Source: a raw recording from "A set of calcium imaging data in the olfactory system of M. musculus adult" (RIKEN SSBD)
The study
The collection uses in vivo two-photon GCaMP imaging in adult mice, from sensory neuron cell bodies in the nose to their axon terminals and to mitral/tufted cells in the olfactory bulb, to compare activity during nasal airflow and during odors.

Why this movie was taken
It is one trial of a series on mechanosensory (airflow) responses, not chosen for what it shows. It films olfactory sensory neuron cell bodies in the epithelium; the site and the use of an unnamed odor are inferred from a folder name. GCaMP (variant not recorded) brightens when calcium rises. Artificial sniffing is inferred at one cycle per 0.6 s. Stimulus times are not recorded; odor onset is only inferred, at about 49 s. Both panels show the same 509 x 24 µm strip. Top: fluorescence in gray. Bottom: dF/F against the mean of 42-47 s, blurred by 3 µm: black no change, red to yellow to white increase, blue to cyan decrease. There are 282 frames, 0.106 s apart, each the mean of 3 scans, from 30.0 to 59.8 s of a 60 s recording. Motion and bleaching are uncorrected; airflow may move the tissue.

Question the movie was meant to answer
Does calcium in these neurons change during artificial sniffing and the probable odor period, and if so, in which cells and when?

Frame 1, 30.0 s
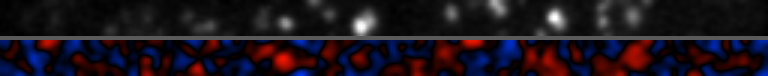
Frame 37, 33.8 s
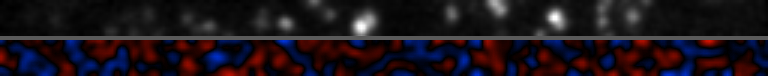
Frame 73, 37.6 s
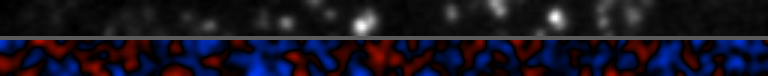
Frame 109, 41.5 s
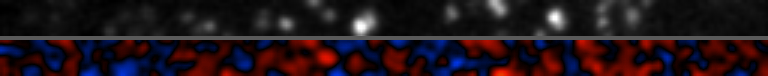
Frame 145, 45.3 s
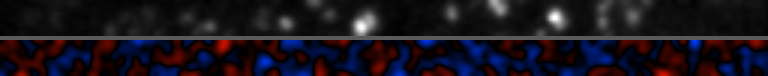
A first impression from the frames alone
The sniff-rate ripple in the strongest responder shrinks in proportion to its brightness once it responds. Seen, from the earlier notes and summary: the ripple is about 8% either way before the odor, about twice that of the brightest pair, and its proportional size roughly halves during the response. Inference: if focus movement simply multiplied this soma's own light, the proportion should stay constant. The drop suggests an additive source, such as light leaking from the adjacent rippling soma, or a small calcium pulse per airflow cycle that is occluded when odor uses the same cascade or the indicator saturates. Established: airflow responses in these neurons appear to use the cAMP cascade. This is the best lead on mechanosensation here, but leakage is at least as likely.

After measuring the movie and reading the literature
Sniff ripple shrinks because the display clips
One smell-sensing cell seems to flicker less with each artificial sniff once it lights up, but probably because it became too bright for the movie's display scale; while it was brightening and still on scale, its flicker grew roughly in step with its brightness in three of three movies.

The test that would decide, the raw unclipped recording, is not available; what follows concerns one cell in three trials of one field.

Artificial sniffing moves air over the olfactory epithelium about 1.67 times per second, and most cell bodies measured here brighten and dim at that rate. The first reader saw the ripple of the strongest odor responder become proportionally smaller once it responds, and suggested light leaking from a neighbour or an airflow-driven calcium signal occluded by odor.

The drop exists in the displayed pixels in three of three movies, from about 10% to 2.4-3.7%. The neighbour above shows none in three of three.

It is probably not biology. The responder becomes so bright that its center is pinned at the display maximum: 56-73% of pixels within 2 px of the center sit at 250 or above. A pinned pixel cannot ripple upward, and the loss fades from center to edge.

Timing separates the explanations. From 48.7 to about 51 s the cell is roughly three times brighter but hardly clipped. In all three movies the absolute ripple has grown 2.4-2.8 fold and stays at 8.1-10.4%, which a constant additive leak would not give. Errors of 14-21% leave room for a moderate fall, and odor-driven steps at each sniff could add to this ripple.

Other cells agree. Three responders that never clip show no significant loss in nine of nine cell-trials, though none becomes as bright. In a non-responder, the bright pair's left cell, the pre-odor ripple is 4.4% at displayed brightness 227 but 1.6% and 1.1% at 243 and 245, which also undermines the comparison with that pair.

Could display processing produce this? Yes. Clipping scaled pre-odor frames and then smoothing by 2 px gives core ripples of 3.6, 2.3 and 2.7% against 3.7, 2.5 and 2.4% observed. The smoothing width was scanned, clipping alone gives only part of the loss, and the matching width makes the cell's edge too bright.

Against this reading: in the main movie the unclipped 6-9 px ring keeps 0.77 of its proportion, reliably below 1, whereas the other two movies include 1. Masked fits also gave a drop, but they were poorly constrained. Some non-responders fell as well (s285 to 0.74 in the main movie), suggesting changing movement, yet s285 rose to 1.30 in movie 61.

That the underlying ripple is movement through focus is inference from its nearly common phase and small lateral shifts. The nearest paper opened, PMC9518861, treats how motion artefacts combine with activity. The probable source, Iwata et al. 2017, could not be read. Nothing biological is left as new.

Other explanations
(1) Additive leak from the soma above: about 0.02 as main cause. It predicts a constant absolute ripple; seen is a 2.4-2.8x rise before clipping, 3 of 3 movies, and a separate pre-odor ripple peak on the responder (5.6 units) with a minimum (1.2) between the two cells.
(2) A calcium pulse per airflow cycle, occluded by odor, or real indicator saturation: about 0.05 as main cause. The unclipped rise keeps 8-10%, and 9 of 9 trials of unclipped responders show no significant loss. A partial effect at full brightness is untested, because the core is off scale there, and other responders never become as bright.
(3) Background or black level inflating the pre-odor percentage: about 0.05 as main cause; dim responders 259 and 635 do not show it.
(4) A decrease in movement late in the trial: about 0.03 as main cause. It could contribute in the main movie (s285 0.74) but not in 61 (s285 1.30), where the core loss is larger.
(5) Separate caveat to the rise test: odor-driven steps at each sniff could replace a lost airflow ripple during the rise. Not excluded; phase (-85 to -92 deg) and size would have to match in three movies.

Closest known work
Nearest opened: PMC9518861 (passages), which models motion artefacts in calcium imaging and discusses multiplicative versus additive interaction with activity. Same: how artefact size scales with activity. Differs: two-channel method, not olfactory, and display clipping was not found in the passages read. Nothing biological is left as new here.
PMC9354957 (opened, passages): sensory neuron cell bodies in living mice, motion corrected; respiration-locked responses in some. Differs: no test of ripple size before versus during odor in the passages read.
PMC7378796 (opened, passages): sensory neuron input locks to sniffing in the bulb. Differs: axon terminals, no such test in the passages read.
PMC7335155 (opened, passages): cell-body imaging adapted from Iwata et al., motion corrected; odor mixtures.
Not available: PMC4299258 (odorant receptors in mechanosensation), PMC8260259 (imaging protocol).

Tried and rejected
Masked Gaussian fits with lateral-shift terms gave responder ripple 13.0 to 5.5%, 13.1 to 4.0% and 12.8 to 3.7%, which taken alone speaks for a loss. They were set aside because the masked core leaves the amplitude poorly constrained, fits of clipped cells diverged, and clipped pre-odor simulations, scaled to a brighter core than observed (247-255), also gave low values (7.6, 1.6, 2.4%). The same fits gave cell 635 10.5 to 8.5%, 10.5 to 7.9% and 11.6 to 10.6%, and cell 259 unstable pre-odor values. Clipping without smoothing explains only part of the drop. Cell 159 is too dim before odor: ratios 1.9-2.9 with intervals from 0.6 to 7. The dF/F panel was not used, as it saturates at +90%.

